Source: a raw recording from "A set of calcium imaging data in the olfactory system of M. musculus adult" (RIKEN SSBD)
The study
In vivo two-photon GCaMP imaging of the adult mouse olfactory system (sensory neuron cell bodies, their axon terminals in bulb glomeruli, and mitral/tufted cells), made to compare activity during nasal airflow and during odors at several dilutions.

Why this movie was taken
It is one trial in a series on olfactory sensory neuron (OSN) cell bodies in the epithelium of an anesthetized mouse; companion trials use amyl acetate, benzaldehyde or nasal airflow alone. Here the odor is valeraldehyde 1:1000, inferred from the file label "Val1000". The indicator is GCaMP3 (brighter when calcium rises). Both panels show the same 378 x 119 µm field. Top: gray fluorescence, fixed contrast, lightly smoothed. Bottom: dF/F against the mean of 4-9 s, with 3 µm blur: black no change, red +18%, yellow +48%, white +90% or more, blue -15%, cyan -30%. 332 frames, 0.105 s apart, 0.0 to 34.8 s of a 35 s recording. Stimulus times were not recorded; onset near 11 s is only inferred from sampled trials of the series, and offset is unknown. There is no breathing trace, no motion or bleaching correction, and detector offset was not subtracted. It is a single trial and may be uneventful.

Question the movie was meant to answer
Does fluorescence of individual OSN cell bodies change during the valeraldehyde trial, and if so in which cells, when and in which direction?

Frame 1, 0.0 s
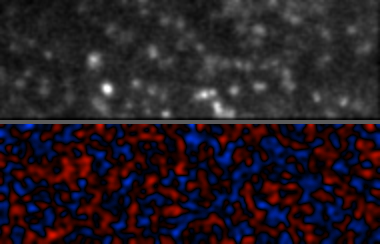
The olfactory sensory neurons here are resting, or firing too weakly to stand out. Each soma belongs to a bipolar neuron that sends a dendrite with odor-sensing cilia to the nasal mucus and an axon to a glomerulus in the bulb. From other work, each mature neuron expresses essentially one odorant receptor type. Binding activates Golf and adenylyl cyclase III. The resulting cAMP opens CNG channels, and calcium entry opens chloride channels that add to the depolarization. Spikes then open voltage-gated calcium channels, so GCaMP3 in the soma probably reports mainly firing, smoothed over hundreds of milliseconds or more.

The trial asks which neurons have receptors that valeraldehyde, a five-carbon aldehyde, can engage at this dilution. A sparse, scattered set would be expected, though airflow alone can also excite some neurons.

A few somata, roughly 10 µm across, stand out from many dim ones. This probably reflects uneven GCaMP3 expression, focal depth or resting calcium, so brightness alone does not identify active cells. Relative to the later 4–9 s baseline, small rises and falls are intermixed across the field and do not follow the bright somata, as expected from single-frame noise. No cell shows a convincing calcium signal yet.

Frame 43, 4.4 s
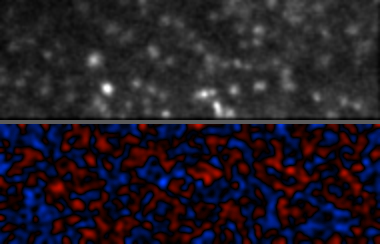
The sensory neurons stay at rest through these first seconds, with no sustained calcium rise or fall in any soma. The bright cells hold their position and intensity, so the same neurons remain in view and nothing has driven them strongly. The small rises and falls rearrange from one moment to the next instead of staying on a soma. The slightly stronger patch among dim cells near the middle of the field at 4.4 s was absent at 3.7 s, so it cannot yet be told from noise.

This quiet does not prove electrical silence. In other recordings, these neurons fire spontaneously at low, irregular rates, partly because their receptors have some basal activity that keeps a little cAMP flowing. GCaMP3 reports isolated spikes poorly, so such firing would probably be hidden here. If breathing-driven airflow is exciting any of these cells, the effect is also too weak to see. This steady state makes a usable baseline for the later odor period.

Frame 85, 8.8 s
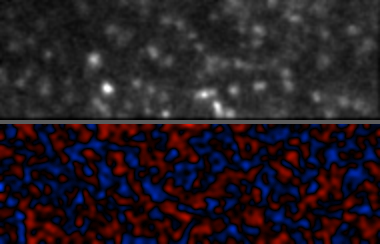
The sensory neurons remain at rest up to 8.8 s: no soma develops a calcium rise or fall that lasts from one sampled moment to the next, and the bright cells keep their positions and relative intensities. The slight rise among dim cells near the middle of the field at 4.4 s is gone by 5.2 s and does not return, so it was most likely noise rather than a neuron starting to fire.

This stretch falls inside the 4–9 s reference period, so a neuron firing steadily throughout would be absorbed into its own baseline and look unchanged. What the quiet does argue against is large calcium transients or a strong drift in individual cells. The receptors are therefore probably working near their basal rate, with too little cAMP signaling to drive a detectable burst. A later rise that stays on one soma for several frames would stand out against this background.

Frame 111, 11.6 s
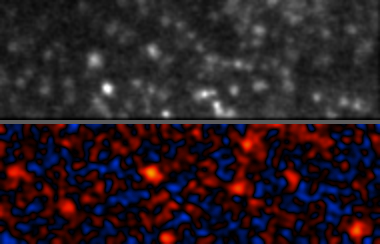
A scattered minority of the sensory neurons is now probably starting to fire together. Through 11.1 s the field still shows only shifting noise. By 11.6 s about half a dozen soma-sized calcium rises stand out, the strongest about 40%, in a moderately bright neuron left of centre. Others include a neuron near the lower right corner, one at the lower edge and some previously dim cells. Several also brighten in raw fluorescence. The brightest resting somata barely change, and there is no matching displacement, which argues against tissue motion or a general brightness change.

The near-simultaneous start suggests a shared stimulus, and the timing fits the inferred onset near 11 s. Valeraldehyde probably engaged receptors on these cells, with cAMP-driven depolarization and spiking bringing calcium into the soma. Scatter among quiet neighbours fits intermingled receptor types. Airflow could contribute, and this trial alone cannot separate the two. No neuron shows a convincing decrease. Persistence over the next frames will test the weaker rises.

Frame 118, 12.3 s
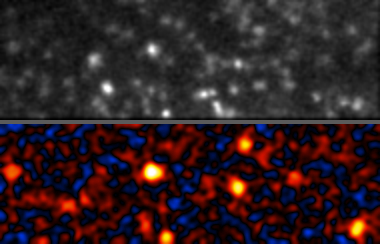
The sensory neurons that began to respond at 11.6 s are now clearly accumulating calcium, which confirms a real, shared activation. The neuron left of centre climbs fastest, from about 40% to the top of the scale (90% or more), and also brightens in raw fluorescence. Four others, two right of centre, one at the lower edge and one near the lower right corner, rise together to roughly 50–60%. Weaker rises, including those near the left edge, stay on the same somata.

A climb spread over more than half a second probably reflects continued spiking, with calcium entering faster than pumps clear it, plus GCaMP3's own lag. The unequal sizes could come from receptors that bind valeraldehyde with different strength, but also from unequal indicator expression or resting calcium. The brightest resting neurons still barely change, so excitation remains confined to a sparse subset. No soma shows a lasting decrease, and airflow remains a possible contributor.

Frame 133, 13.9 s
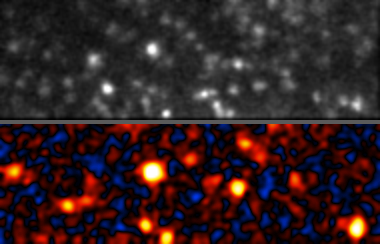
The responding sensory neurons are still accumulating calcium, and the response is filling in as weaker cells join. The strongest neuron, left of centre, has passed the top of the scale; its raw fluorescence is more than doubled and still creeping up. The lower-right neuron and the lower of the two right of centre climb further, to roughly 80–85% and 70%. Cells near the left edge, below and left of the strongest neuron, and the left-hand one near the lower edge rise more slowly, from about 25–30% to 40–50%. A dim neuron between the strongest cell and the upper right-of-centre one starts about a second after the first responders and reaches 25–30%. Several other dim somata now hold 20–30%.

The slower climbs probably reflect weaker receptor drive and lower firing rates. The upper right-of-centre neuron instead levels off near 45%, as if entry and clearance balance. Calcium-dependent adaptation of transduction could contribute, but GCaMP3's slow decay would mask falling spike rates. One bright resting neuron, left of the strongest, also settles about 15% above baseline, a small but steady rise; the other bright cells stay flat. No lasting decrease appears.

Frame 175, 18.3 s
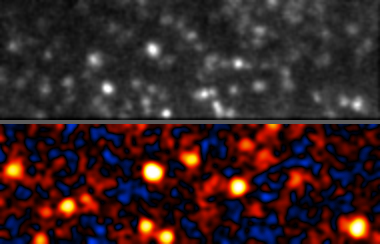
The responding sensory neurons keep their calcium high while most of the weaker ones are still gaining, so their time courses diverge. The lower-right neuron and the lower one right of centre level off near 85% by about 16 s, and the strongest cell holds a flat plateau above the scale. The dim neuron to the right of the strongest builds steadily from about 25–30% to 50%. The left-edge cell and the one below and left of the strongest reach nearly 60%, the right-hand lower-edge cell about 70%, and its left-hand partner about 60%. A soma cut by the upper edge climbs from under 20% to about 35%, and one near the lower left edge to about 30–35%. The upper right-of-centre neuron instead slips slightly, from about 43% to 37%. A few dim cells that had been quiet, including one just below the left-hand lower-edge cell, creep up to 15–20%.

Rising and falling cells side by side argue against bleaching or a focus shift as the main cause. The small decline could reflect adaptation, perhaps calmodulin-dependent feedback on CNG channels, which attenuates neural responses during prolonged cAMP exposure (PMC7198493), or falling drive on a less sensitive receptor. Slow climbers probably keep firing, with calcium entry still outpacing clearance. The odor could still be present, but these slow signals cannot establish that.

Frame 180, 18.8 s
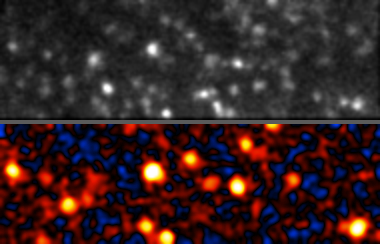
The responding sensory neurons hold their raised calcium over this half second, so entry and clearance stay near balance. The strongest cell remains above the top of the scale. The lower neuron right of centre and the lower-right one flicker in the 80–90% range, without a trend.

The upper right-of-centre neuron swings between about 27% and 47% from frame to frame, but its average of 35–40% matches the preceding seconds. These swings are what noise in a dim cell would produce, so they are not evidence of a renewed burst or of breath-locked odor delivery; brief changes in its firing could hide inside them.

The soma cut by the upper edge, right of centre, is steadily raised at about 35–40% and is another responder. Dim cells on either side of the lower right-of-centre neuron also stay about 20% above baseline, more than noise explains once frames are averaged, so they are probably weakly driven. No soma shows a lasting decrease.

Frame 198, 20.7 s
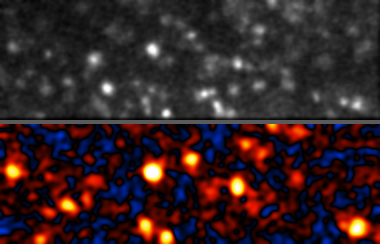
The responding sensory neurons sustain their calcium plateau for another two seconds, more than nine seconds after it began. The strongest neuron stays above the top of the scale, the lower-right cell holds near 88%, and the lower right-of-centre cell near 80%. The left-edge, lower-edge and other mid-strength responders hold roughly 50–65%, with at most a slight easing in the lower-edge pair. The dim neuron right of the strongest is still climbing, to about 60%. GCaMP3 itself decays within about a second (fluorescence decay rates of 1–5 per second are reported for such indicators, PMC4630588), so continued firing is more likely than residual indicator signal alone, although slow somatic clearance could help. Odor probably still reaches the cilia, or transduction outlasts it.

The upper right-of-centre neuron averages 35%, continuing its slow decline, while a dim cell just beside it holds steady at about 25%. The two dim cells flanking the lower right-of-centre neuron stay near 20%. The cell just below the left-hand lower-edge responder keeps gaining slowly, to almost 30%, so recruitment of the slowest cells is not finished. No soma shows lasting suppression.

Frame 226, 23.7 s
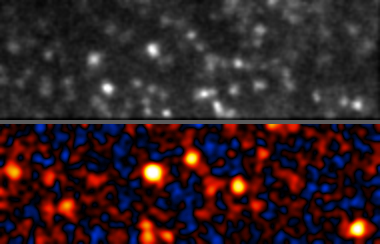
The sensory neuron population leaves its plateau, and most responders begin losing calcium within about a second of each other. From about 21–22 s, the left-edge neuron slides from about 60% to 43%, and the cell below and left of the strongest one and the lower-edge pair fall from 50–65% to 30–35%, dimming in raw fluorescence too. The upper right-of-centre neuron drops from 35% to below 20%. The lower right-of-centre cell falls from 80% to under 60%. The strongest neuron is still above the scale, but raw fluorescence shows it has begun to decline, losing roughly a tenth to a fifth of its rise; the lower-right cell eases to just under 80%. The dim neuron right of the strongest slips to about 50%, while the soma cut by the upper edge holds near 40%.

Steady bright nonresponders argue against bleaching or focal drift. The near-common start suggests that a shared drive fell, most simply that odor delivery ended near 21 s, although no stimulus record confirms it. Extrusion now probably exceeds calcium entry. Less sensitive receptors would lose odor first, but adaptation could add to the spread. Against this trend, the cell just below the left-hand lower-edge responder peaks now at about 33%, so it is a separate, slower neuron. No lasting drop below baseline appears.

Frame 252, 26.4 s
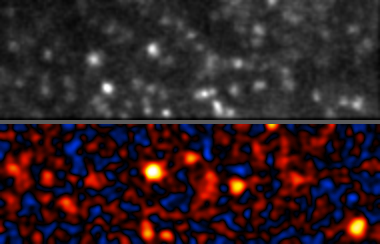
The sensory neurons continue to recover, strong and weak responders alike. The lower-right neuron falls from just under 80% to about 60%, with a quick step near 25.5 s, and dims in raw fluorescence. The strongest cell keeps dimming there too, down to about a doubling of its resting signal. The dim neuron to its right drops from about 50% to 30%, and the lower right-of-centre cell from about 56% to 44%. The soma cut by the upper edge, which had held near 40%, now falls to about 25%. The left-edge cell slides to the low 30s, the cell below and left of the strongest and the lower-edge pair to about 20%, and the upper right-of-centre neuron nearly to baseline.

Calcium extrusion now outpaces entry in most responders. The fall takes seconds, longer than GCaMP3 decay alone would usually take, so firing probably wanes gradually, perhaps as odor clears from the mucus or transduction adapts; slow somatic calcium clearance could contribute. The cell just below the left-hand lower-edge responder is an exception, holding about 30%, and a dim cell farther left, toward the left-edge responder, which rose slowly from about 16 s, is only now at its peak of about 25%. The bright nonresponders stay steady, again arguing against bleaching or focal drift. No soma shows a lasting drop below baseline.

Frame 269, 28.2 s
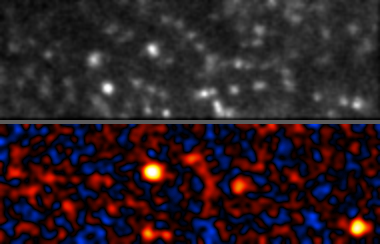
The sensory neurons keep recovering, at rates that differ between cells. The strongest neuron still reads at the top of the scale, but its raw fluorescence goes on falling steadily, so calcium is leaving it as before. The lower-right neuron drops below 60% by 27 s and then barely changes. The lower right-of-centre cell eases from about 44% to just under 40%, the dim neuron right of the strongest to the low 20s, and the left-edge cell to about 25%. The cell below and left of the strongest and both members of the lower-edge pair are down to about 15%, and the soma cut by the upper edge to 15–20%. The upper right-of-centre neuron is back at baseline.

The slow cell just below the left-hand lower-edge responder still holds about 30% and now outshines both of its neighbours. Weak continued calcium entry, from residual odor on a sensitive receptor or from longer-lasting transduction, could sustain it, as could slow calcium extrusion. The brief levelling of the lower-right cell might have the same causes, but one second of it is too short to tell from fluctuation. No soma falls lastingly below baseline.

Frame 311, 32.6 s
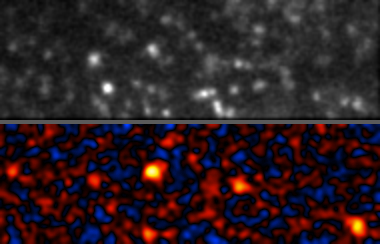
The two strongest sensory neurons go on losing calcium slowly. The lower-right neuron slides from just under 60% to about 45%. The strongest cell drops below the top of the scale from about 30 s and reads roughly 75% by 32.6 s, with raw fluorescence falling in parallel. Both remain active-looking about 21 s after the response began. Falls this slow probably mean that spiking tapers while residual odor clears from the cilia or transduction winds down, although slow somatic calcium extrusion could also prolong them.

The lower right-of-centre neuron declines only slightly, from just under 40% to about 33%. The slow cell just below the left-hand lower-edge responder stays near 28% while both lower-edge responders beside it are at about 10% or less, so weak calcium entry may persist in it. The dim neuron right of the strongest cell sinks almost into the noise, and the left-edge neuron to about 15%.

The bright resting neuron left of the strongest cell still sits about 10–15% above baseline, the level it has kept since shortly after the response began. That is a weak but lasting rise rather than late recruitment. No soma falls lastingly below baseline.

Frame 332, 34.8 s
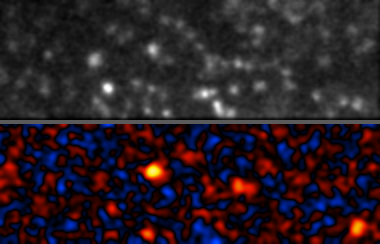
The most strongly driven sensory neurons still hold raised calcium when the recording ends, about 23 s after the response began, so recovery is incomplete. The strongest neuron averages about 65% and is still falling, and the lower-right one is near 43%. The lower right-of-centre neuron eases to about 25%, the slow cell below the left-hand lower-edge responder stays near 28%, and the left-edge neuron is just above the noise. Residual odor on sensitive receptors, outlasting transduction or slow calcium clearance could each sustain this tail. The bright neuron left of the strongest cell keeps its small rise of about 13%.

Across the trial, about fourteen scattered somata gained more than 20% in the plateau and several more gained 10–20%. The strongest started between 11.1 and 11.6 s; weaker ones joined over the next seconds. Most neighbours, including most of the brightest, barely changed, and no soma showed lasting suppression. That sparse pattern fits receptor-specific activation by valeraldehyde. The companion airflow trial supports this for the strongest two: there nearly all somata rise weakly, and these two gain only about 10–15%.

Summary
Each olfactory sensory neuron generally expresses one receptor type. Odor binding raises cAMP, opens CNG channels and drives spiking, and the calcium that enters the soma brightens GCaMP3. From 0 to 11.1 s no soma showed a lasting change, so the neurons were at rest or firing too weakly to detect. Between 11.1 and 11.6 s about half a dozen scattered somata began to gain calcium almost together. By about 12.3 s the strongest, left of centre, reached the top of the scale; its raw fluorescence then plateaued at more than double. Others climbed over the following seconds. The plateau lasted to about 21 s, which probably required continued firing. Most responders, including the strongest, then began to decline at about 21–22 s, with weak ones recovering fastest, as calcium extrusion presumably overtook entry. The shared start suggests that stimulation ended near 21 s, but no record confirms it. Recovery was incomplete at 34.8 s: the strongest cell was still raised by about 65% and the lower-right one by about 43%. Most neighbours, including the brightest resting cell, barely changed, and drift stayed under half a micrometre, which argues against bleaching or focal drift.

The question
Yes: about fourteen somata gained more than 20%, several more gained 10–20%, and none showed a lasting decrease beyond small edge effects of drift. The clearest are the neuron left of centre, the lower-right cell, the lower right-of-centre cell, the left-edge cell, the one below and left of the strongest, and the lower-edge pair. One bright resting soma left of the strongest kept a rise of only about 15%. The companion trials, which show nearly the same field, help with cause. Airflow alone raised almost every soma weakly, from about 10 s to a peak near 20 s, mostly by 5–35%. The strongest and lower-right cells gained only 10–15% there and almost nothing with amyl acetate or benzaldehyde, so valeraldehyde is the likely cause of their large responses. The lower right-of-centre cell also responded strongly to amyl acetate and by about 30% to airflow, and the right-hand lower-edge cell by about 30% to airflow, so those are less specific. Small rises, such as in the bright soma left of the strongest, could be airflow-driven. Each condition is one trial without stimulus times, and uncorrected detector offset and scale saturation make amplitudes approximate.

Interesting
1. Responders differ in time course. The upper right-of-centre cell levelled off near 45% by 12.5 s and faded, while the dim cell right of the strongest started about a second later than the first and rose slowly to about 60% at 20 s. Receptor affinity or adaptation could differ. Confidence is moderate; test with repeated trials across dilutions and timed odor delivery.

2. The strongest cells recover last, staying raised about 23 s after the response began. Sensitive receptors may still detect residual odor, or calcium clearance may be slow. The persistence is clear but the cause is not. Compare shorter pulses, with a photoionization detector tracking the odor and electrical recordings tracking spikes.

3. A few weak cells are slow and persistent. Just below the left-hand lower-edge responder, which peaks near 18 s and is almost recovered by 32 s, lies a separate soma about 9 µm away. It builds to about 33% at 23 s and still holds 28% at the end. Another dim cell, toward the left edge, peaks only at about 25 s. Confidence that the lower-edge soma is a different neuron is high; why it is slow is unknown. Slow odor access or clearance, or slow calcium handling, could each explain it. Test with repeated trials, separate cell masks and volumetric imaging.

